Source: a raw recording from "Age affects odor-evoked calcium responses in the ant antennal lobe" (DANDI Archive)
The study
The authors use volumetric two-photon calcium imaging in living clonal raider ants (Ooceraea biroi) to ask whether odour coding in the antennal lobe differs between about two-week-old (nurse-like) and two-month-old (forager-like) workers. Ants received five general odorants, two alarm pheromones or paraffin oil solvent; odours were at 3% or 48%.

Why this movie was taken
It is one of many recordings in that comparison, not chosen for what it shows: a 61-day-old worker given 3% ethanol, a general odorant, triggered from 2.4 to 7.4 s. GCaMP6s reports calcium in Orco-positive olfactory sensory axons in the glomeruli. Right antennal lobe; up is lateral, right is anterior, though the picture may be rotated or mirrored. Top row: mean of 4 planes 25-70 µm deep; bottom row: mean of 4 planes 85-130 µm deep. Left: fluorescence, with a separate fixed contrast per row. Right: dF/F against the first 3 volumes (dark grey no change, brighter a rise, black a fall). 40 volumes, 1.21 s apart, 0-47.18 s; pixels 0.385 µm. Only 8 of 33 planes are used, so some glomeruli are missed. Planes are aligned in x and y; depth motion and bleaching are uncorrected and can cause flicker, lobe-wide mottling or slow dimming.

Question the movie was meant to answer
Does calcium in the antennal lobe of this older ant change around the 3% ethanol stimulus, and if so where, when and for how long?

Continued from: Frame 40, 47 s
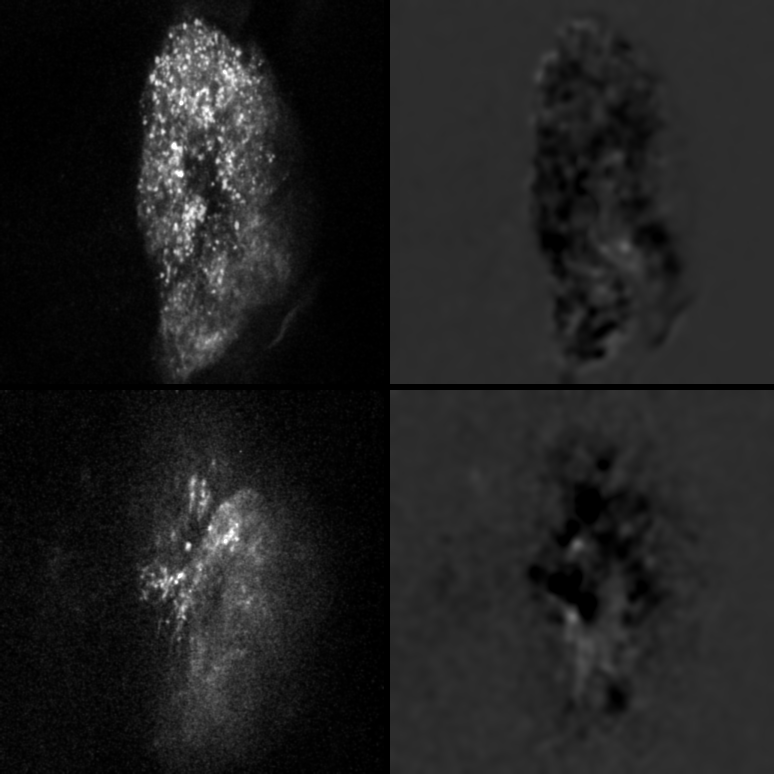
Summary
Odour receptors working with Orco drive antennal sensory neurons, whose axons deliver that input to glomeruli in the antennal lobe. GCaMP6s reports calcium in these axons, not the lobe's output. At rest (0-2 s), densely punctate shallow terminals surrounded a dim core, and deeper terminals formed bright clusters. During ethanol (2.4-7.4 s), no glomerulus showed a clear, sustained calcium rise. The deep lateral cluster gained about 10% in one volume at 4 s but was back at baseline at 5 s and below it at 6 s; the deep posterior cluster fell from 4 s and stayed low. Shallow terminals dropped abruptly at 12 s; much of the lobe partly recovered by 15 s, but its posterior side stayed about 15% down. The deep lateral cluster fell from 11 s, came back to within about 10% of baseline at 24 s and 29-30 s, and ended low at 47 s. A small posterior shallow patch rose by nearly 30% at 15 s and declined over about 15 s; an anterior shallow patch waxed and waned, staying above baseline from 23 s. Terminals that sharpened as they brightened, paired gains and losses, and a nearby fibre that changed with them suggest that the lobe moved in depth, with a lasting displacement. Lower resting activity and bleaching may have added to the dimming.

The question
Partly. The sampled axons show no clear ethanol-evoked rise, so there is no response location or duration to give. The 7 s frame, late in the pulse, lacks a glomerular rise; the 12, 24, 34 and 47 s frames show no clear delayed response. The lateral cluster's brief gain at 4 s has the right timing, but it followed focus and was a fall at that time in this ant's second ethanol trial. The posterior cluster's fall is the only lasting change of cluster size to begin during odour. Inhibition could cause it, but a similar fall occurs in that second trial and in an alarm pheromone trial, so it is not specific to ethanol; its persistence and the signs of movement make displacement likelier. One deep punctum brightened at 5 s, and briefly at 4 s in the second ethanol trial, but it is far smaller than a glomerulus and its brightness changed before odour could act. Weak input hidden by motion, input to unsampled glomeruli, or detection by neurons without Orco, as fruit flies may use for ethanol (PMC3527413), remains possible. One trial in one ant says nothing about age.

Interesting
1. The lobe seems to revisit similar positions, but incompletely: the shallow pattern at 39 s resembles 34 s while the deep one does not, and 40 s resembles 36 s in the medial shallow lobe and, more weakly, in the deep planes. Muscle activity or haemolymph pumping might move it. Movement is fairly likely, its cause a guess; faster imaging with all planes, while filming body movements, could test this.

2. The anterior shallow patch, about one glomerulus in size, brightens at 16-17, 21 and 23 s, then stays raised and peaks at 46 s, without odour. It could reflect spontaneous firing of one receptor class. Confidence is low because dark edges adjoin it; three-dimensional registration, a calcium-insensitive reference label and recordings after silencing the antenna would help.

3. Deep terminals form coarser, sparser clusters than the fine shallow puncta. Glomerular groups may differ in axon number, terminal size or indicator level. The contrast is visible, but scattering and plane averaging could exaggerate it; confidence is moderate to low. High-resolution imaging of fixed, cleared brains with membrane and synaptic labels could test it.

